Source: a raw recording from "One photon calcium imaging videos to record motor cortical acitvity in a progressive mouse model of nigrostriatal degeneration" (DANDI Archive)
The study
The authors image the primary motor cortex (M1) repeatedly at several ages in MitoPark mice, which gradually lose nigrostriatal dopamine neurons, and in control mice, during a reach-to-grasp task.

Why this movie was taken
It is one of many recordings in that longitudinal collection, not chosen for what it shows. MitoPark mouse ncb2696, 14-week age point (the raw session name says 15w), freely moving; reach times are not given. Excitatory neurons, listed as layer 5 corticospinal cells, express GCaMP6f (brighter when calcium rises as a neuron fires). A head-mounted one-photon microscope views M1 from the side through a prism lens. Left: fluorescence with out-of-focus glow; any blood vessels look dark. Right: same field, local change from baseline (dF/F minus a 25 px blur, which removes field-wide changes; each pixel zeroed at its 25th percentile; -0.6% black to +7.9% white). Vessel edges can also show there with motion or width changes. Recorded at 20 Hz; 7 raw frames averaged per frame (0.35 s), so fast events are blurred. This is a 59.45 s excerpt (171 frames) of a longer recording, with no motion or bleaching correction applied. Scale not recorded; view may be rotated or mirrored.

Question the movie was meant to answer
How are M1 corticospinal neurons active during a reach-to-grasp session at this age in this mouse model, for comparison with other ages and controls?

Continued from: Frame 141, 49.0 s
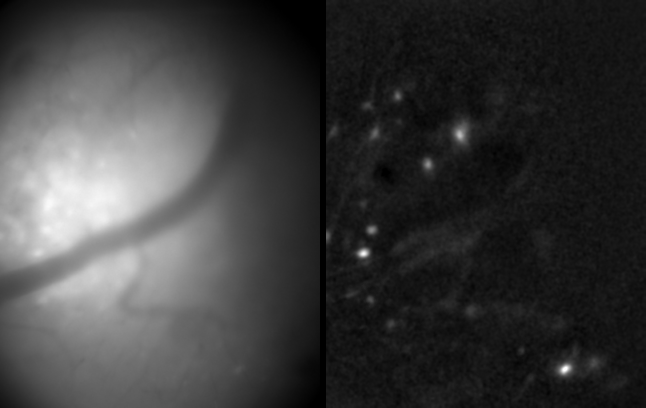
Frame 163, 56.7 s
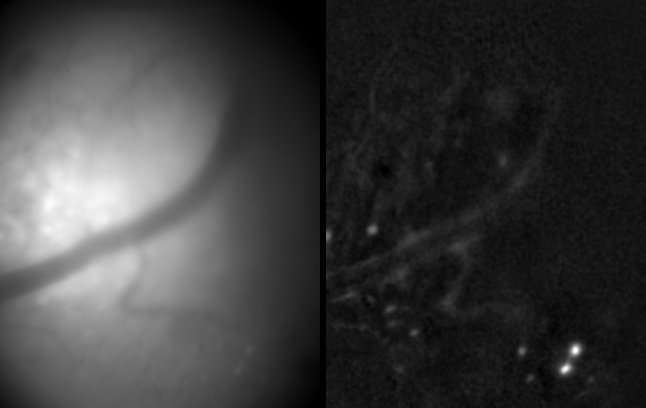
Corticospinal activity fades in most of the brightly labelled tissue and concentrates far across the vessel. The neuron that flared at 49.0 s peaks near 49.3 s, stretches into an elongated signal at 50.4 s, then breaks into two dim spots by 52.8 s, so a neighbour probably joined it. A compact cell beside it fires repeatedly until about 52.5 s, then clears. Of two neurons near the vessel, one loses its calcium within a few seconds while the other stays raised to the end, probably through continued spiking. The strongest neuron stays dark, consistent with prolonged silence.

Far across the vessel, the compact neuron dims by 52.8 s as its neighbour appears; the neighbour is at the ceiling by 55.3 s, and both are very bright at 56.7 s. This shows a second bout overlapping a neighbour's, perhaps with shared input. Both change unusually slowly, the neighbour rising over about 4 s and the first cell taking about 5 s to fall by less than half, so slow calcium or indicator recovery may lengthen their bouts. Two nearby cells rise together at 53.9 s, peak near 54.6 s and fade faster. Nearer the vessel, another flares at 55.3 s with a short process, possibly a dendrite.

The large vessel's edges and its branch brighten together, so a focus shift or shared narrowing is likely.

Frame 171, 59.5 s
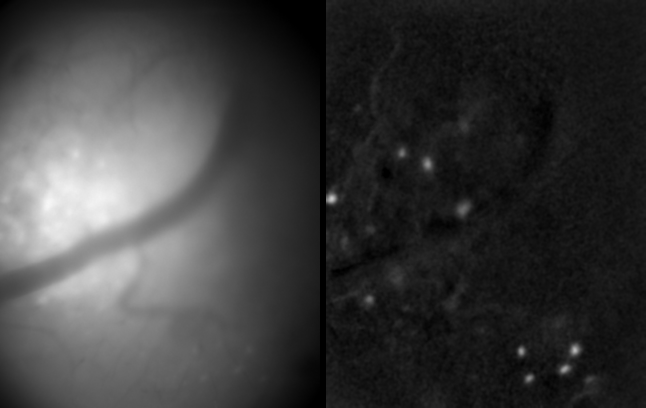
Corticospinal firing broadens from the far pair to two of its neighbours, then returns to the brightly labelled tissue. Far across the vessel, those neighbours climb within about a second of each other, one peaking at 57.7 s and the other at 58.1 to 58.4 s, and both dim while the original pair slowly loses calcium. They are the same two cells that rose together near 54 s, so this is a second joint bout. The overlap could reflect shared input, although the cell that led then is the one that lags now. A faint glow nearby is probably a deeper cell or neuropil.

In the bright tissue, the neuron near the vessel peaks at 57.0 s and clears. One spot of the paired source lights up then, dips, peaks again near 58.1 to 58.4 s and brightens once more at 59.5 s, probably firing anew as a neighbour joins. A cell at the field edge strengthens from 58.1 s. Just across the vessel, a neuron flares at 57.7 s and fades. The strongest neuron of the earlier recording stays dark.

A cell beside the large vessel rises from 59.1 s, although the vessel edge darkens too, so movement may contribute. Without reach times, this sparse turnover cannot be assigned to movement or dopamine loss.

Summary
Layer 5 corticospinal cells carry M1 output to the spinal cord. Firing admits calcium, which brightens GCaMP6f, and clearance then dims it. Activity stayed sparse and staggered: of 67 clearly active sites, 3 to 14 were bright at any moment. Most transients lost half their signal in about 1 to 1.5 s, so decays alone rarely show whether firing stopped or tapered. One neuron in the brightly labelled tissue dominated. It was above the display ceiling at 0.0 s, recovered from a dip by 5.2 s, weakened by 12.2 s and fired weakly near 16.4 and 18.2 s. It was probably part of the surge from 22.4 s, fired strongly again at 25.9 to 28.7 s, and had a long bout from 32.5 to about 37.5 s. It then cleared and stayed dark from about 46 s. Others had briefer turns: an adjacent pair at 13.3–13.6 s, a cluster beside the large vessel at 17.1–18.5 s, and a far cell across the vessel at 16.1–20.3 s. Two far neighbours brightened together near 54 and 58 s, and four far cells were active at 59.5 s.

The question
The movie answers it partly. At 14 weeks in this mouse, corticospinal neurons can still fire strongly, with asynchronous bouts lasting from about a second to several seconds. On average about 11% of active sites were bright at once. Two control clips of the same age gave about 8% and 15% by the same measure, with similar decay times, so sparse, staggered activity is not by itself a sign of dopamine loss. That comparison is rough, because each clip has its own contrast and field. In other work, dopamine depletion shifts the excitability of M1 pyramidal neurons in a layer-specific way (PMC8525657), which spike rates aligned to reaches would be needed to detect here. Reach times are missing, and one mouse at one age cannot show an effect. Blur subtraction removes shared field-wide activity, the display hides peaks, and uncorrected movement, though under half a pixel, affects vessel edges and some signals.

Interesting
1. The dominant neuron switches from prolonged firing to prolonged quiet. Its raw contrast against surrounding tissue falls from about 18% to below 6%, lower than in its earlier lulls near 15 and 21 s, and stays flat to the end. Because the baseline is the lowest quarter of the clip, darkness need not mean inhibition. I am confident of the drop, less of its cause. Motion-corrected traces aligned to behaviour, then electrophysiology, would test this.

2. Two far neighbours fired together near 54 and 58 s, which could mean shared input. Confidence is low: over the whole clip their signals are uncorrelated, after 35 s they correlate only slightly better than most time-shifted versions, and the leader changes. The full recording, after removing scattered light, would test it.

3. A few far cells rise over 2 to 4 s and take several seconds to fall by half, while cells beside them recover in 1 to 2 s. Prolonged firing could do this, but so could heavy indicator expression; GCaMP can disturb calcium channels and accumulate in nuclei (PMC5904127). Checking for nuclear filling would help.

4. The large vessel darkened abruptly at 18.9 s and more mildly at 28.3 and 36.0 s. It looked 2 to 3% wider, almost only on the bright-tissue side, while that tissue shifted sideways and the edges stayed sharp. Movement or a small dilation fits better than a focus shift. A calcium-independent vessel label with head-motion records would separate them.

